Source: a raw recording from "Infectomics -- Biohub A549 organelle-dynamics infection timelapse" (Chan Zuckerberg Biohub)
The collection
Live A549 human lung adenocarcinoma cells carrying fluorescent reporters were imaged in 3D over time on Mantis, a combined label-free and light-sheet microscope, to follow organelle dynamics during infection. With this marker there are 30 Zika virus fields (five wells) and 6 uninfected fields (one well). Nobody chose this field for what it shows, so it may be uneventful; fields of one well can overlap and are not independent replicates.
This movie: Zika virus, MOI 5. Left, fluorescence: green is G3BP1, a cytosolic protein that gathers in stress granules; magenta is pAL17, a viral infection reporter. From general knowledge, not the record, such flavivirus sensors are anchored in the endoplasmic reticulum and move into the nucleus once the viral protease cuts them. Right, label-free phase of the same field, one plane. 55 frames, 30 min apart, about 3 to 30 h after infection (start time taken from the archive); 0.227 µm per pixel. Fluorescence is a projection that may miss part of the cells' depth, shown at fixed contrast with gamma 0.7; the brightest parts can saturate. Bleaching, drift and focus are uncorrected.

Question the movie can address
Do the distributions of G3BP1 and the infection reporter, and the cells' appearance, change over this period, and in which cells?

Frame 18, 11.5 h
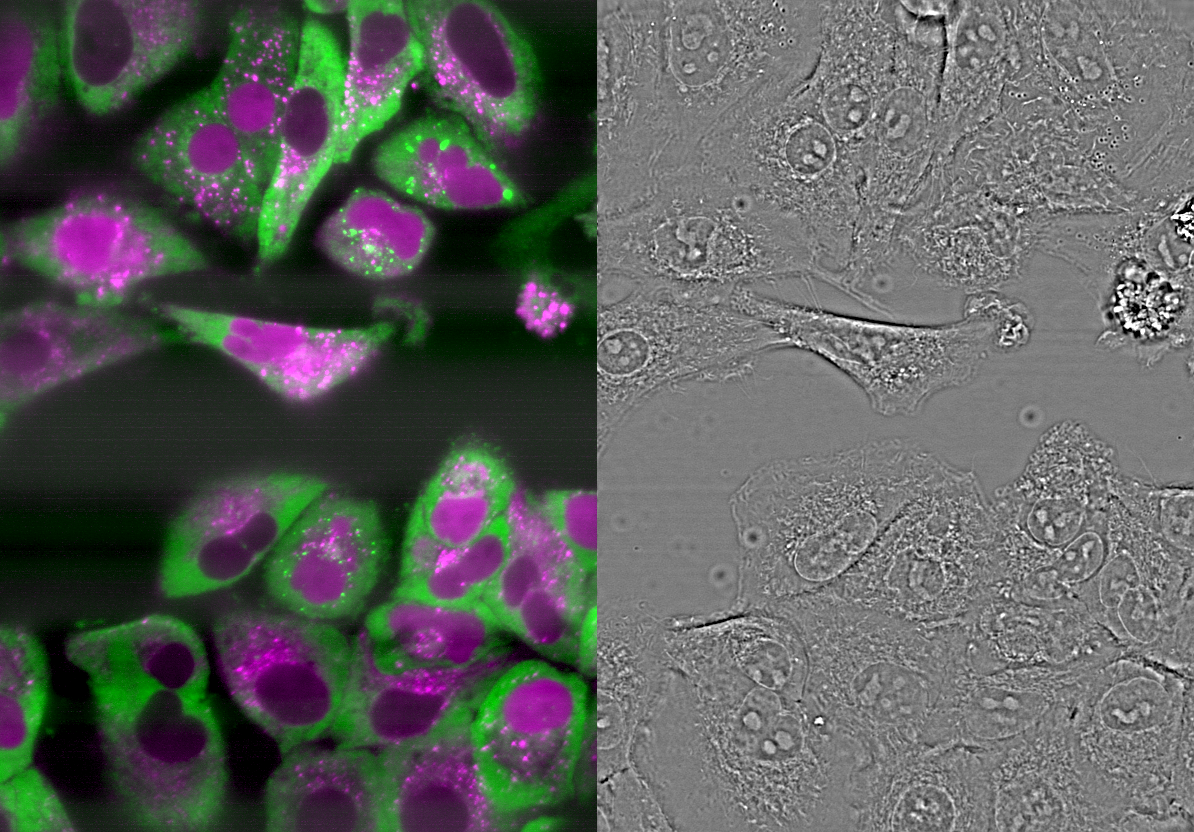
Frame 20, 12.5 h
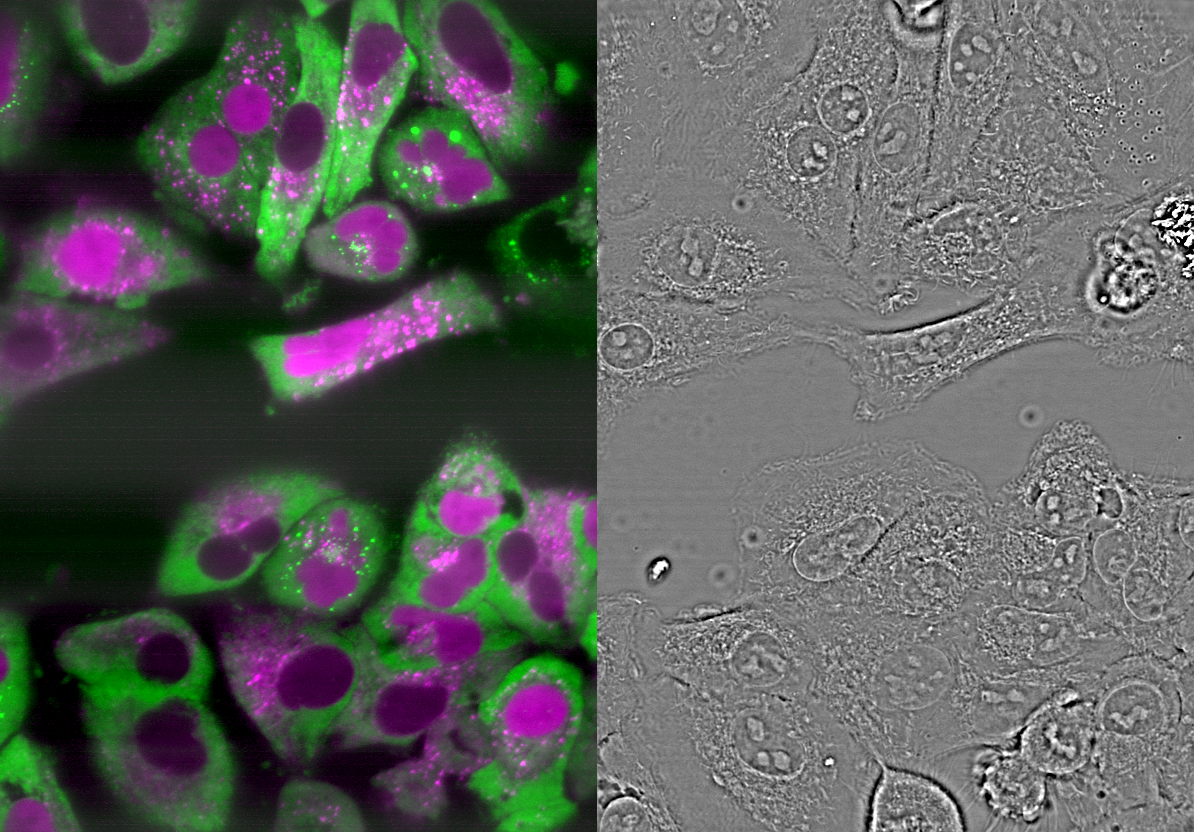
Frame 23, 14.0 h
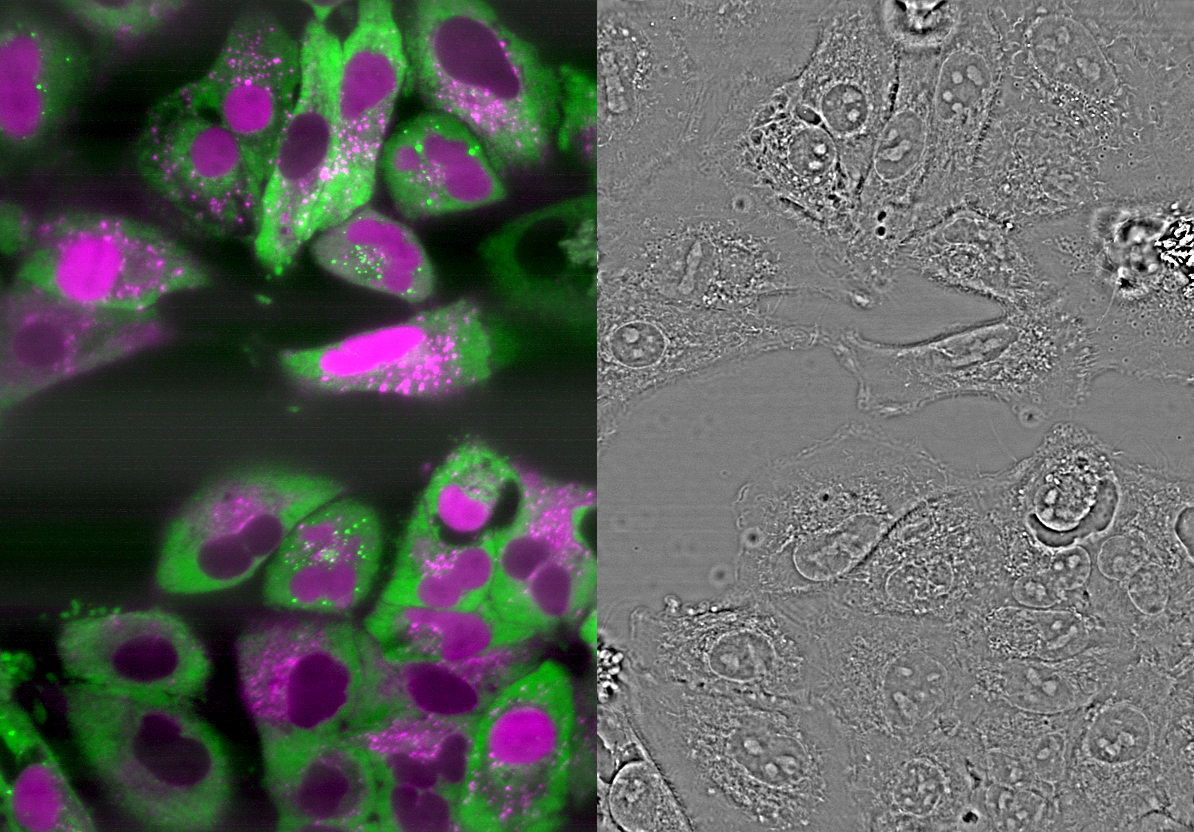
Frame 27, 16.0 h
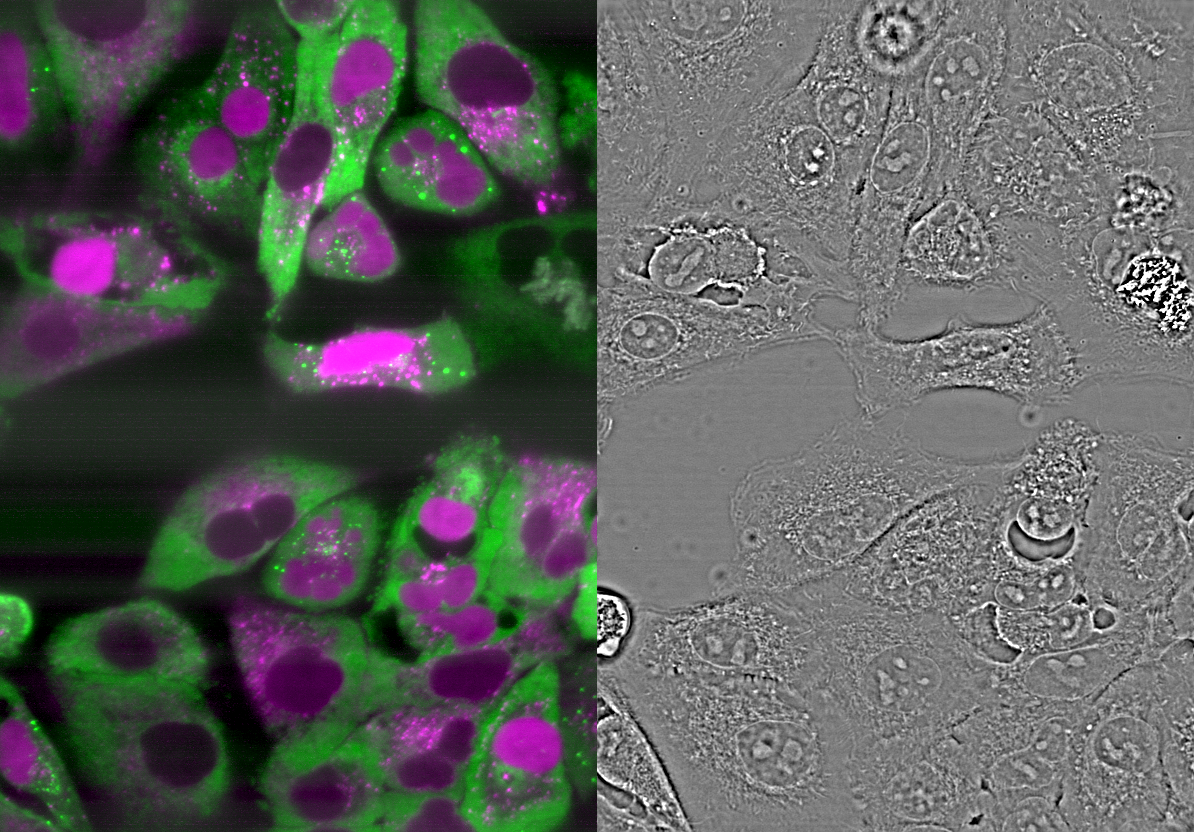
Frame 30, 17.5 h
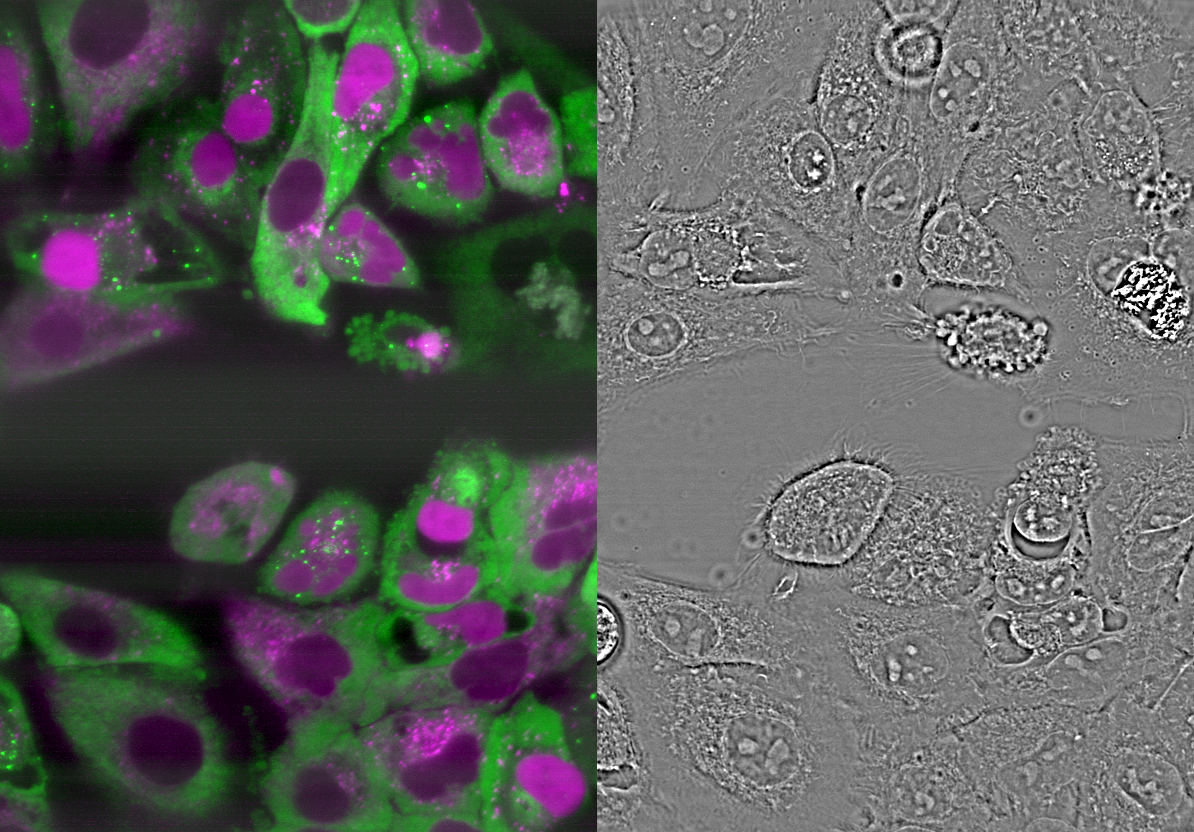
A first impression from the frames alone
Stress foci in cells without detectable sensor cleavage cluster in time and place with the death of a neighbour. The pale cell shows scattered G3BP1 foci at 12.0-12.5 h, beside a cell that collapsed at 11.0 h, and loses them by 13.0 h, about when that body's pAL17 clumps disappear. Small foci return from about 23.0 h, around the time the adjoining upper sister blebs (23.5 h). The tapered lower cell shows clear foci at 21.5-22.0 h, when debris of the cell that had just died lies at its tip. Three coincidences suggest that dying cells trigger brief translation arrest in neighbours, perhaps through released RNA, ATP or cytokines, or through debris uptake. That would help explain why foci and nuclear sensor overlap only partly. Against it: in the second episode foci are visible slightly before overt blebbing, the elongated cell touches a corpse at 18.5-19.5 h without clear foci, and the pale cell carries too little pAL17 to rule out its own infection.

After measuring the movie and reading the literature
Stress spots near dying cells: link not supported
In a Zika-infected culture two cells without a clear infection signal formed stress granules around the time neighbours died, but only one of three flare-ups came after its supposed trigger, and two other deaths that were checked closely were followed by none.

First, what could not be tested: neither cell can be shown infected or uninfected, because no viral stain exists; and no full, hand-checked census of deaths and foci was made.

Stress granules are clusters of stalled messenger RNA and protein, marked here by G3BP1. The first reader saw them in two cells without nuclear infection sensor and proposed that dying neighbours cause them.

The foci exist in both cells, in three episodes. The pale cell has none before 11.0 h, a peak of nine at 12.0 h, 0-1 from 13.5 to 22.5 h, 8-15 per frame between 23.0 and 25.5 h, and none after 26.5 h. In the tapered cell they start at 21.0 h, peak at 21.5-22.0 h and persist in small form.

Missing sensor cleavage says little. The pale cell has no measurable reporter. The tapered cell's nuclear ratio stays near 1.0, no higher than in its foci-poor sister, which speaks against my own preferred reading as much as for it.

Death came first in one of three episodes (11.0 h, foci clear at 12.0 h), in the same frame in one, and a frame late in one. A cell that died beside the pale cell at 17.5 h was followed by no clear foci for about five hours. In an uninfected field a cell collapsed at 24.0 h between touching neighbours, without foci over 2.5 h; this shows only that such a death is not sufficient. An automated near-far comparison found a small excess in this field, larger than all 32 time-shifted versions, and none in 3 of 3 other infected wells. Its detector also catches non-deaths.

Foci do track infection: 26-46% of sensor-positive nuclei across four infected fields have many foci, against 0 of 78 with that ratio in two control fields. These are repeated detections, not independent cells.

Could the data's form produce this? Projection of part of the depth, fixed contrast and gamma do not readily create green-only foci that come and go together, but foci outside the projected depth would be missed, and half-hour frames miss shorter responses. The counterexamples are therefore not absolute. The mask also leaves out part of the pale cell.

My best account is infection-linked granules cycling in poorly reported cells, at about 0.55; cause is inferred. Paracrine granules (PMC8976915) are the main alternative, and granules in a minority of Zika-infected cells are known (PMC6613768). The record has no paper. Here 'not real' refers to the death link, not to the foci.

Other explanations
1) Paracrine granules in uninfected bystanders from infected cells in general. For: precedent in calicivirus (PMC8976915); complete dissolution; no sign of infection in either cell. Against: few sensor-low cells respond, and not together; the published granules vanish within 20 min of removing the stimulus, while one episode here lasts about 3.5 h. About 0.20.
2) A neighbour's death triggers foci (the finding). For: 1 of 3 episodes in the right order with a 1 h lag, 1 of 3 in the same frame; in this field a small near-far excess in sensor-low nuclei (3.5 vs 1.9% and 6.7 vs 3.1%), with 0 of 32 time shifts as large. Against: this field suggested the idea; 0 of 3 other infected wells repeat it; 1 of 3 episodes in the wrong order; silent deaths. About 0.10.
3) Other local stress (recent division, contact, light, the pale cell's refractile inclusion that enters view at frames 17-18). Controls under the same imaging lack foci; the tapered cell divided about 3.5 h before. About 0.12.
4) Artefact or engulfed debris. Foci are green only, whereas the first corpse is rich in pAL17; many appear and vanish together. About 0.03.

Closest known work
Nearest, passages opened: PMC8976915. Feline calicivirus; uninfected bystander cells assemble G3BP1 foci, and virus-free supernatant induces small numerous 'paracrine granules' within 10 min that vanish within 20 min of removal. Same: reversible G3BP1 foci in apparently uninfected cells near infected ones. Differs: other virus, soluble signal, no individual neighbour's death, infection excluded by stain. 
PMC6613768, passages opened: ZIKV MOI 5, 24 h, Huh7; about 10% of infected cells have TIA-1 foci, 1-25% by marker. Same: a minority of infected cells has foci. Differs: fixed cells, no death or neighbour analysis.
PMC7008361 and PMC7307175 (abstracts only): RNase L bodies or RNase L-driven antiviral granules; a possible identity of the small late foci. 
PMC9640912 (abstract only): dengue protease-cleavage live reporter.
Left as new: only the idea that a particular neighbour's death is the trigger, which is not supported here. One search for that idea found no match.

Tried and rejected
Field-wide green spot counts: contaminated by cell edges and texture, controls similar. Box counts in the pale cell: high edge background, replaced by a cytoplasm mask. First death detector caught mitoses and texture; the stricter one still catches non-deaths (51 events in B5, 70 in a control), so its null is weak and would dilute a real effect. Nuclear ratio >1.5 also occurs in controls (78 detections), so it is an imperfect infection marker. The tapered cell's small rise in ratio was dropped as evidence of infection, since its foci-poor sister is no lower. The pale cell's bright mass was dropped as a viral compartment: it is refractile and bright in both channels.

